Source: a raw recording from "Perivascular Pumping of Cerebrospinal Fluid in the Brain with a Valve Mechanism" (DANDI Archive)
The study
The authors image penetrating branches of the middle cerebral artery in living mice, at two depths (0 and 100 µm), and puff air on the whiskers to study functional hyperemia, the blood-flow response to neural activity. They ask how motion of the artery wall could pump cerebrospinal fluid along the spaces around these vessels.

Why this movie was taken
It is one of many similar recordings collected to follow arteries before, during and after whisker stimulation; it was not chosen for what it shows and may be uneventful. A living female C57BL/6JRj mouse, 80 days old, is imaged at the upper plane (0 µm). FITC dye in the blood makes vessel lumens bright, so their width reports vessel diameter; the vessel wall and cerebrospinal fluid are not labelled. One grayscale panel: the round profile near the centre is the penetrating artery in cross-section, with other vessels around it. Baseline 0-30 s, air puffs 30-60 s (protocol timing), no stimulus 60-89 s. Each of the 178 frames averages 57 raw frames (about 0.5 s), so heartbeat pulsation is not resolved. Contrast is fixed; motion and bleaching are uncorrected. Comb-like edges are a scan artefact. The scale is not recorded, and the picture may be rotated or mirrored.

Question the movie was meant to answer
Does the diameter of the penetrating artery change around whisker stimulation, and if so when and how?

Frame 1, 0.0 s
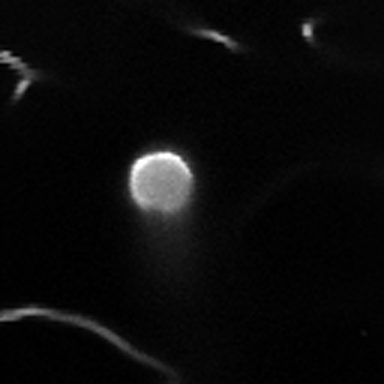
A penetrating branch of the middle cerebral artery carries blood from the brain surface down into the cortex, and here it is caught near the top of that dive, its lumen a nearly round disc of FITC-labelled plasma. Red cells exclude the dye, so the brighter crescent along part of the edge is probably a plasma-rich, cell-poor layer next to the endothelium, although vessel tilt could also make the rim uneven. The faint haze trailing from the opposite side suggests that the artery slants out of the focal plane. Much thinner vessels nearby, one running as a long curved segment, are probably capillaries or other small microvessels.

Around the lumen, in the dark, sit unlabelled smooth muscle and a cerebrospinal fluid space. Smooth muscle tone sets the diameter. In other work, active neurons, interneurons, astrocytes and endothelium release or relay signals that relax this muscle, and the artery widens within seconds. That widening would squeeze the surrounding fluid space, which is the pumping idea being tested with whisker puffs from 30 s.

At this first baseline moment the artery is open and well perfused, with a clear outline. One frame cannot show whether its tone is steady; spontaneous slow oscillations of arterial diameter are common at rest, so the baseline matters.

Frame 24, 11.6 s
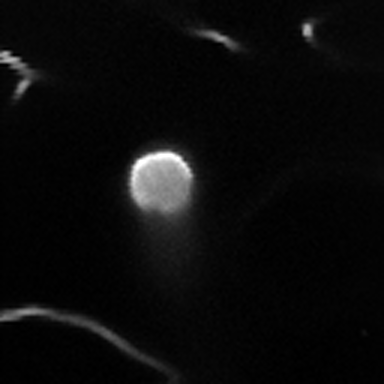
The artery holds its diameter through these first 12 s of baseline. Its lumen stays within about half a percent of its mean width, so the smooth muscle is probably keeping a steady partial contraction against blood pressure, with no spontaneous dilation or constriction so far. Slow vasomotion in other work often cycles over roughly 10 s, so any such oscillation here is very small.

The neighbouring microvessels keep their position and width too, which argues that the tissue has not shifted enough to hide or mimic a change in the artery. A shallow notch on the side facing the haze keeps about the same depth. With the wall unlabelled, it could be a fold, a nearby branch point or an effect of the vessel's slant.

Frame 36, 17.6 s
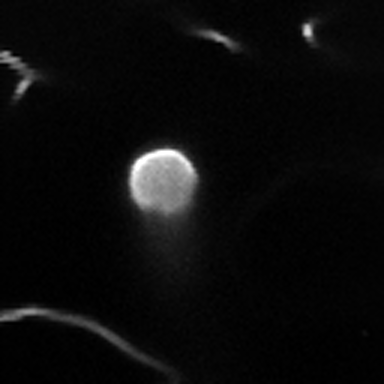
The artery begins to widen on its own, about 12 s before the first scheduled puff. Its lumen holds steady until about 16.6 s, then grows within roughly a second to about 4-5% wider across, far more than its earlier variation. Smooth muscle around it has probably relaxed, letting blood pressure push the wall outward. Such early dilation fits spontaneous vasomotion or, in other work, a burst of neural activity from arousal, whisking or body movement (PMC8802326), none of which is recorded here.

The widening is lopsided: the wall moves out mostly on one flank and along the bright crescent, while the opposite flank barely shifts. Tissue may resist unevenly around the vessel, or its slant may distort the section. The microvessels stay in place, arguing against sideways tissue drift, though a small focus change remains possible. If the brain boundary holds, this wall motion would narrow the unlabelled fluid space. The baseline is therefore no longer steady.

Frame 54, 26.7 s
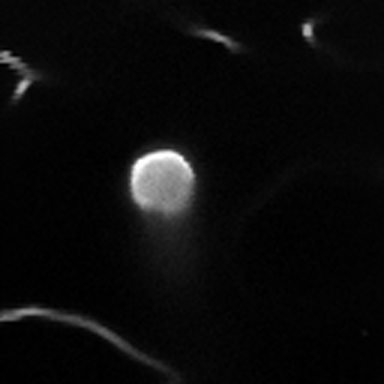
The artery completes its spontaneous dilation and narrows again before the puffs are due. Its lumen keeps growing for another second or so, peaks about 7% above baseline at about 19-20 s, then shrinks steadily, so that by 26.7 s it is roughly 5% narrower than at the peak and within about 1% of its width before the event. Opening took under 3 s and closing has already lasted six. The smooth muscle is probably regaining tone as a brief relaxing signal fades, with calcium and myosin activity rebuilding the contraction. Slow vasomotion or a short bout of arousal or movement would both fit.

The flank that moved out most also retreats most, and the crescent side follows, while the opposite flank ends slightly inside its starting place. The microvessels hold their places. This return along nearly the same path supports a real wall movement in a vessel held unevenly, although a transient focus shift in a slanted artery is not excluded. If the outer boundary stays put, the fluid space would now be reopening. Puff responses must be judged against this natural swing.

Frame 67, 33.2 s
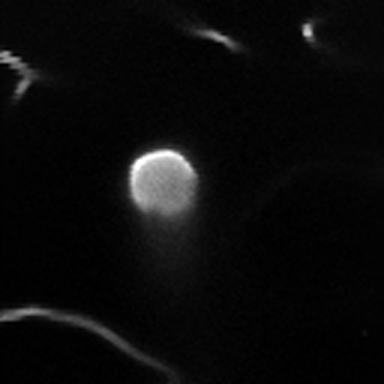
The artery starts to dilate again about 2 s after the scheduled start of the whisker puffs, a delay that fits functional hyperemia. Its lumen first finishes narrowing and holds steady from about 29 to 31.7 s, so smooth muscle tone had settled before this event. It edges wider from 32.2 s and accelerates, and by 33.2 s the lumen is about 4-5% wider than on that plateau.

Whisker input has probably activated local neurons, whose signals (in other work nitric oxide, potassium and prostaglandins, PMC8569710) lower smooth muscle calcium and let blood pressure push the wall outward. The same flank bulges most, as in the spontaneous event, but the crescent side, the haze side and the opposite flank move out too. The microvessels stay in place.

Timing alone cannot prove cause: the rise is still smaller than the unprompted one, and puff-evoked arousal or another spontaneous swing could contribute.

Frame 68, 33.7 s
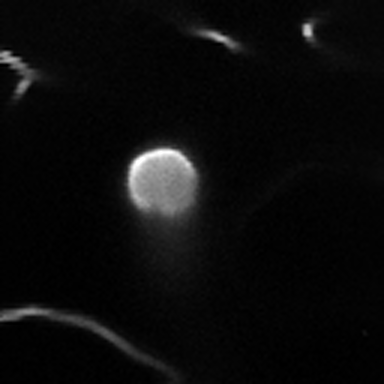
The artery keeps widening, so smooth muscle relaxation is probably still building about 4 s into the scheduled puffs. Its lumen gains roughly another 3% across in this half second, as fast a step as any so far in the recording. That puts it about 8% above the pre-dilation plateau, already slightly past the 7% peak of the spontaneous event, so the response no longer looks smaller.

The wall now advances most along the bright crescent and on the flank that barely took part in the spontaneous event, while the formerly mobile flank gains less. The tethering is therefore not fixed to one side; patchy muscle relaxation or a slight displacement of the vessel could shift the balance. The neighbouring microvessels barely move, which favours wall movement over sideways drift, though a slight focus change could contribute.

Such widening matters because resistance depends steeply on diameter: if it extended along the vessel at constant pressure, flow could rise by about a third. Flow itself is not measured here. The cause remains open, since puff-evoked signalling, arousal and spontaneous vasomotion could all open the artery this fast.

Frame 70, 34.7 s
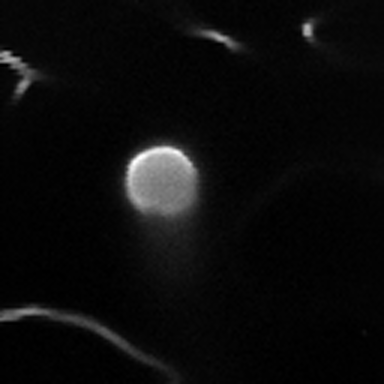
The artery keeps opening almost 5 s into the scheduled puffs, so the signal relaxing its smooth muscle has probably not yet faded. Its lumen gains about another 3% across in this second, with no reversal, bringing it to roughly 11% above the pre-dilation plateau. This now clearly exceeds the unprompted event, which peaked near 7%. The gain is about half as fast as in the previous half second, so the dilation is starting to level off.

The crescent and the flank that stayed still in the unprompted event now move outward most, while the formerly mobile flank, already displaced, hardly gains. The whole circumference except the haze side has therefore widened. The microvessels hold their places to within a very small shift, but a slight focus change remains possible.

Lumen area would be up by over a fifth, and if the outer boundary is fixed, that volume would come from the fluid space on both flanks and the crescent side. Arousal or vasomotion could still contribute.

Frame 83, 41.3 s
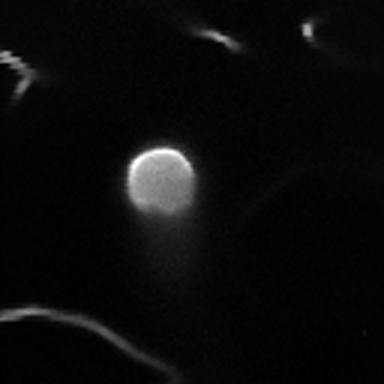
The artery stops dilating and begins to narrow while the puffs are still scheduled, so its smooth muscle is probably regaining tone before the stimulus ends. Its lumen stays at its widest, about 10-11% above the pre-puff plateau, from about 34.7 to 38.2 s, then shrinks by roughly 4% by 41.3 s, leaving it about 6% wider than the plateau. Opening again outpaced closing, as in the spontaneous event.

An early peak within about 5 s of puff onset fits functional hyperemia, and in awake mice neuronal calcium declines during 30 s of whisker puffs. Arterioles in that work nevertheless went on widening while the puffs lasted (PMC9780254), so this early closing is not the typical sustained response. A brief arousal response or another vasomotion cycle would look similar.

Both flanks, the crescent side and the haze side all draw in, so the closing is more even than the first part of the opening. The microvessels keep their places, though a small focus change remains possible. If the outer boundary holds, the fluid space is partly reopening.

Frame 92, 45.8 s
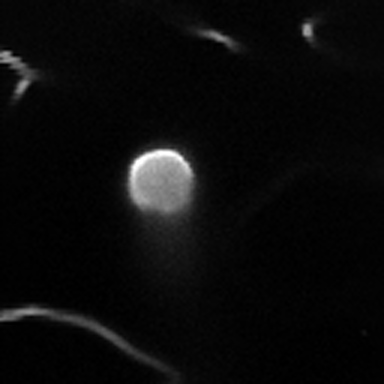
The artery keeps constricting and is approaching its pre-puff width by 45.8 s, about 14 s before the puffs are scheduled to end. Its lumen loses another 3-4% across in small steps, more slowly than in the preceding few seconds, leaving it about 2.5% above the plateau. Only a small part of the dilation remains, and it is still fading, so there is no large sustained response.

Smooth muscle has probably rebuilt most of its resting tone, either because neurons adapted to the puffs or because a brief arousal signal faded. A vasomotion cycle like the unprompted one would also end this way, so the early return does not identify the cause.

Both flanks and the crescent side draw inward while the microvessels hold position, supporting true narrowing. If the outer boundary holds, the fluid space has regained most of its lost volume.

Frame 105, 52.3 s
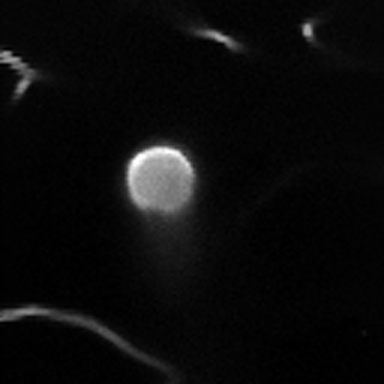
The artery begins a third dilation about 22 s into the puffs, with no new scheduled stimulus onset to explain it. Its lumen first drifts about 2% narrower and by about 50 s is within 1% of its pre-puff width, so resting tone had nearly returned. From 51.3 s it widens by more than 5% in a second, and the second half of that gain is faster than the first. Smooth muscle has probably relaxed again, letting pressure push the wall out.

The three openings start about 15-19 s apart, the first before any puff. That spacing hints at a slow intrinsic rhythm or repeated arousal and weakens the case for the puffs as sole cause of the second. A late puff response is also possible: in awake mice, smooth muscle calcium dropped twice during 30 s of whisker puffs, at about 2.5 s and again between 20 and 30 s (PMC9780254). Renewed whisking could act here too.

The crescent side moves most and the flank that led the first event least, while the haze side does not advance. The microvessels shift very slightly the same way, so a small tissue movement may contribute.

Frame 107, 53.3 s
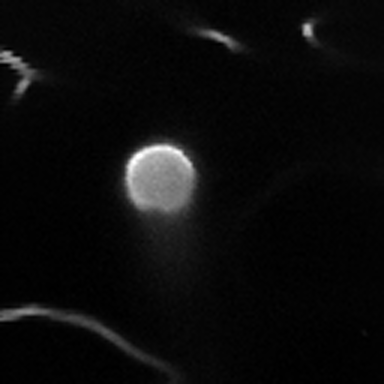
The artery keeps dilating for another half second and then almost stops, about 23 s into the scheduled puffs. Its lumen gains roughly 3% across, nearly all of it by 52.8 s, and now stands between 9 and 10% above the pre-puff width, larger than the unprompted event and a little smaller than the second. The abrupt levelling would fit a relaxing signal near its peak or a wall that stiffens as it stretches.

The wall advances along the crescent and on the flank that was quiet in the unprompted event; the other flank hardly gains, and the haze side draws back slightly. The whole section has therefore moved toward the crescent by about 6% of its width as it opened. The haze side may be tethered, or the vessel may be pushed sideways or tilt. Neighbouring microvessels move the same way by much less, so tissue drift explains only part of it. The notch deepens as the lumen widens, which argues against a fold that pressure smooths out; a branch point or the vessel's slant is more likely.

Renewed puff signalling, arousal and vasomotion all remain possible.

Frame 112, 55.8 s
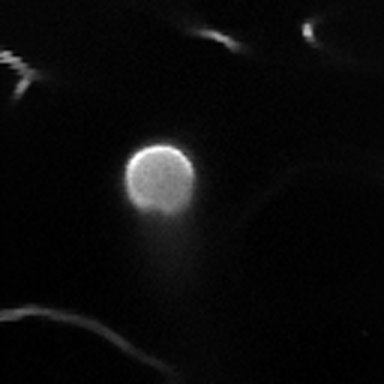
The artery stops widening and holds near its third peak about 26 s into the puffs, so the relaxing signal and the smooth muscle's returning tone are probably close to balance. Its lumen stays at about the 53.3 s width until 54.8 s. By 55.8 s it is about 1% narrower, with the crescent edging inward most, so constriction has probably just begun.

The new event is in the long curved microvessel, which loses over a third of its brightness along its whole length, most of it in the last half second. It keeps its width and place, the artery's outline does not jump, and the very faint vessel on the artery's other side shows no lasting opposite change, so a shift in depth is an unlikely cause. Red cells exclude the dye, so the vessel has probably filled with more closely packed cells, as would happen if flow through it slowed or its haematocrit rose. Flow is not measured here, and nothing shows whether the artery's dilation is connected with it.

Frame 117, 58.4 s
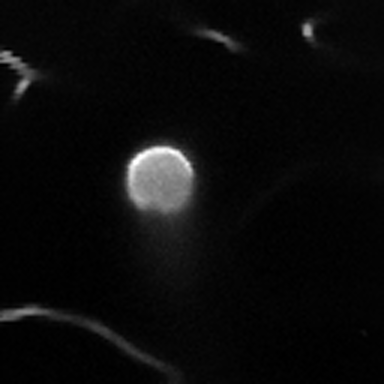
The artery is now clearly constricting about 28 s into the scheduled puffs, so its smooth muscle is probably regaining tone before the stimulus ends. Its lumen loses about 2.5-3% across in small steps over 2.6 s and stands about 6% above the pre-puff width. That bears out the slight narrowing seen at 55.8 s as the start of closing. The third event now resembles the other two, with a fast opening, a short peak and a slower return. The crescent side and the flank that advanced with it retreat most, while the other flank and the haze side barely shift. Because this closing starts before the scheduled end of the puffs, stimulus withdrawal cannot have triggered it.

The long curved microvessel stays dim, and at 56.3 and 57.3 s its lumen breaks into bright plasma stretches and darker gaps. At normal speed red cells would blur out over a half-second average, so visible segments suggest cells moving slowly or briefly stalled. Such transient stalls occur in other work on mouse cortex (PMC12340613). Their cause is not visible here.

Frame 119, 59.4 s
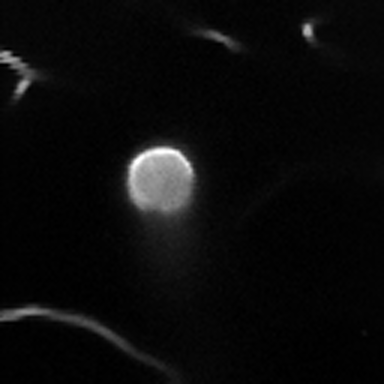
The artery goes on narrowing slowly in the last second before the puffs are due to end, so its smooth muscle is probably still regaining tone. Its lumen loses about 1% across, at the same pace as in the preceding seconds, as the crescent side and one flank edge inward and the opposite flank stays put. The artery remains about 5% wider than before the puffs.

The long curved microvessel brightens at 58.9 s almost to its usual level and is evenly filled again, so red cell passage through it has probably returned to normal after about 3 s. The artery's steady closing shows no break at that moment, so the two events do not look tightly linked.

The artery thus reaches the scheduled end of stimulation already past its third peak and about half reconstricted. Any further narrowing after 60 s could simply continue this return, so it would be weak evidence for an effect of stopping the puffs.

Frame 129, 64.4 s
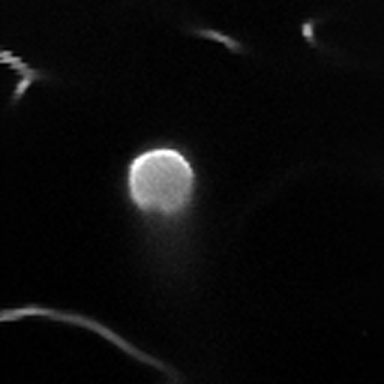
The artery pauses and then continues its third constriction during the first 4 s after the scheduled end of the puffs, so its smooth muscle has probably rebuilt most of its resting tone. Its lumen stays at about 4-5% above the pre-puff width until roughly 62 s, then resumes narrowing, and ends about 2.5% above it. The pace does not quicken around 60 s, so the end of the puffs left no clear mark; a small off-response holding the artery open for those 2 s is possible but cannot be told from ordinary variation.

The crescent side and one flank draw inward most, while the haze side stays slightly inside its starting place. The microvessels hold position.

The coming seconds offer a test: an intrinsic rhythm or repeated arousal at the earlier 15-19 s spacing would reopen the artery near 67-71 s without puffs, although three events are too few to establish a rhythm.

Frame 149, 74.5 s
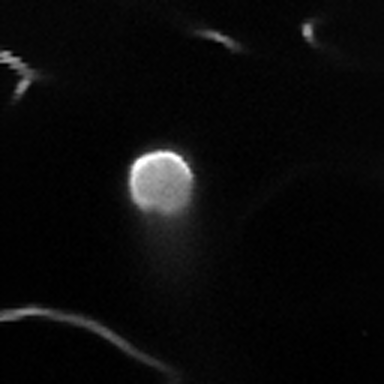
The artery keeps closing very slowly and does not reopen in the predicted 67-71 s window, so its smooth muscle has probably kept and slightly increased its tone for about 14 s after the scheduled end of the puffs. Its lumen drifts from about 2.5% to about 0.5% above its starting width without any step, as the crescent side draws in most. This looks like the slow tail of the third constriction.

The missing fourth opening weakens the idea of a regular 15-19 s rhythm. Irregular vasomotion or arousal bouts remain possible, and so does a puff contribution to the second and third openings, though the first came without puffs. With little wall motion, this artery would be displacing little fluid around itself now.

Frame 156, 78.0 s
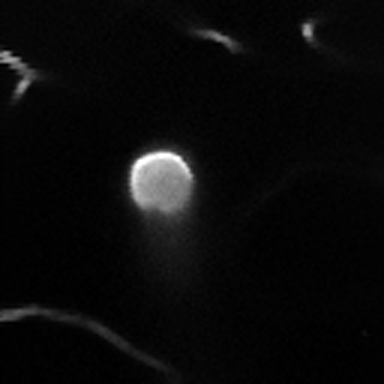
The artery stays close to its resting width about 18 s after the scheduled end of the puffs, so its smooth muscle is probably keeping a steady tone. Its lumen narrows by only about 1% across, continuing the earlier slow drift, and no dilation appears.

The change is in the long curved microvessel, which loses about half its brightness between 77.0 and 78.0 s along its whole length, without narrowing or shifting sideways. The faint vessel beyond the artery does not brighten as it dims, and the artery's outline and the other microvessels keep their places, so a shift in depth is unlikely. Red cells packing the lumen more tightly, with less dye-filled plasma between them, is the simpler reading, as would follow if flow slowed or more cells entered this branch.

The same vessel dimmed at 55.8 s near the artery's third peak. Its return with the artery at rest shows that arterial dilation is not needed for it.

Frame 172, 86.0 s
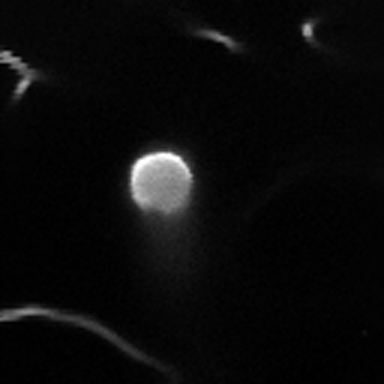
The artery narrows by only about another 1% over 8 s, to 26 s after the scheduled end of the puffs, so its smooth muscle probably holds a nearly steady tone. Its lumen is now about 1.5% below its starting width, and no fourth dilation appears.

The event is still in the long curved microvessel, where blood cells probably pass slowly or stall briefly. It stays dim until about 82 s, partly recovers, then at 84.5 s breaks into bright plasma segments and dark gaps; by 86.0 s it is continuous again and brightening. Red cells exclude the dye, and at normal speed they would blur out over a half-second average, so visible gaps suggest cells that barely moved. Together with the dimming that began at 77-78 s, the disturbance has lasted about 9 s. In other work, capillaries stall like this, sometimes because a leukocyte lodges in them (PMC12340613, PMC11710767); the cause is not visible here.

The artery and the faint vessel stay much the same, which argues against a focus shift.

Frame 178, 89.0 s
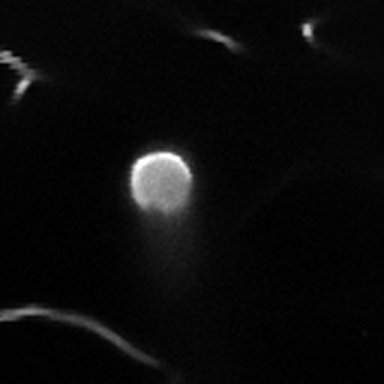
The artery ends the recording about 2% narrower than it began, so its smooth muscle probably holds a tone slightly above the starting level, unless a slow focus drift in this slanted vessel accounts for it. Its lumen changes by less than 1% across in these last 3 s. The long curved microvessel is back to full brightness along most of its length, so the slow passage of cells has ended, although its far end goes dark; a cluster of cells held up there or a local change in depth could do that. The artery's notch and the faint vessel do not change.

Over the whole recording, the artery opened three times: by about 7% before the puffs, by about 11% from roughly 2 s after their scheduled start, and by 9-10% from about 22 s into them. The second fits functional hyperemia, but the unprompted first opening means this single trial cannot separate it from arousal or vasomotion. The quiet last 25 s or so leaves a puff contribution possible.

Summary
The penetrating artery carries blood into the cortex, and the tone of its unlabelled smooth muscle, working against blood pressure, sets the FITC-filled lumen's width. The artery held steady until about 16.6 s, then opened unprompted by about 7%, peaked at 19-20 s and was nearly back by 27 s. It reopened from about 32 s, just after the scheduled puff onset, stayed widest from 34.7 to 38.2 s (about 11% above its plateau) and was still about 2.5% wide at 45.8 s. A third opening of 9-10% began after 51.3 s, held from 53 to 55 s and had mostly closed by 64.4 s. The artery then narrowed very slowly, ending about 2% below its starting width at 89 s.

Smooth muscle probably relaxed and regained tone each time, driven by neural signals, arousal or vasomotion, none of which was recorded. Each widening would narrow the surrounding fluid space if its outer boundary stayed fixed, but that space is unlabelled, so no fluid movement is shown.

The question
The movie answers partly. Diameter clearly changes: the artery is about 8% wider at 33.7 s and 6-7% wider at 52.3 s than at baseline, 2-3% wider at 64.4 s, and slightly narrower at 89.0 s. The second dilation starts about 2 s after scheduled puff onset and is the largest, which fits functional hyperemia. It fades while puffs are still due. The third starts 22 s into the puffs; a late second phase of smooth muscle relaxation is known in awake mice during 30 s puffing (PMC9780254). Stopping the puffs leaves no clear mark.

Cause is not settled by this trial, because a dilation of 7% began near 16.6 s without puffs. Four other recordings from the same study help: in three of them, two from this mouse and one from another, the artery also opens about 2 s after puff onset, which makes a real puff response probable. In another upper-plane recording of this mouse the artery also opened unprompted near 17 s and again near 71 s, so neither the quiet baseline nor the quiet end here can be taken as typical. Behaviour needs to be recorded alongside repeated trials.

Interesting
1. The artery wall moves unevenly, and the favoured side changes. One flank and the crescent side lead the unprompted event; the second starts on that flank and spreads to the opposite one; the crescent side and the opposite flank lead the third, when the whole section also shifts toward the crescent by about 6% of its width. One fixed tether would not do this; patchy muscle relaxation, tilt or displacement of the vessel could. Confidence is good for the change of side, lower for its cause. Fast volume imaging with labelled muscle and fluid space would test it.

2. The artery opens within 2-3 s but takes 9 s or more to close in all three events, and its fastest opening is about four to six times faster than its fastest closing. Relaxation may outpace the rebuilding of contraction, or the signal may fade slowly. If the fluid space follows the wall, it would empty faster than it refills. I am sure of the asymmetry but not of its cause; smooth muscle calcium imaging alongside diameter would help.

3. The long curved microvessel twice fills with darker, segmented contents, for about 3 s from 55.3 s and for about 9 s from 77 s, with clear gaps at 56.3, 57.3 and 84.5 s. Red cells probably packed closely and slowed or stalled. The second episode came with the artery at rest, so arterial dilation is not required. Confidence is moderate; fast line scans with labelled leukocytes could test it.

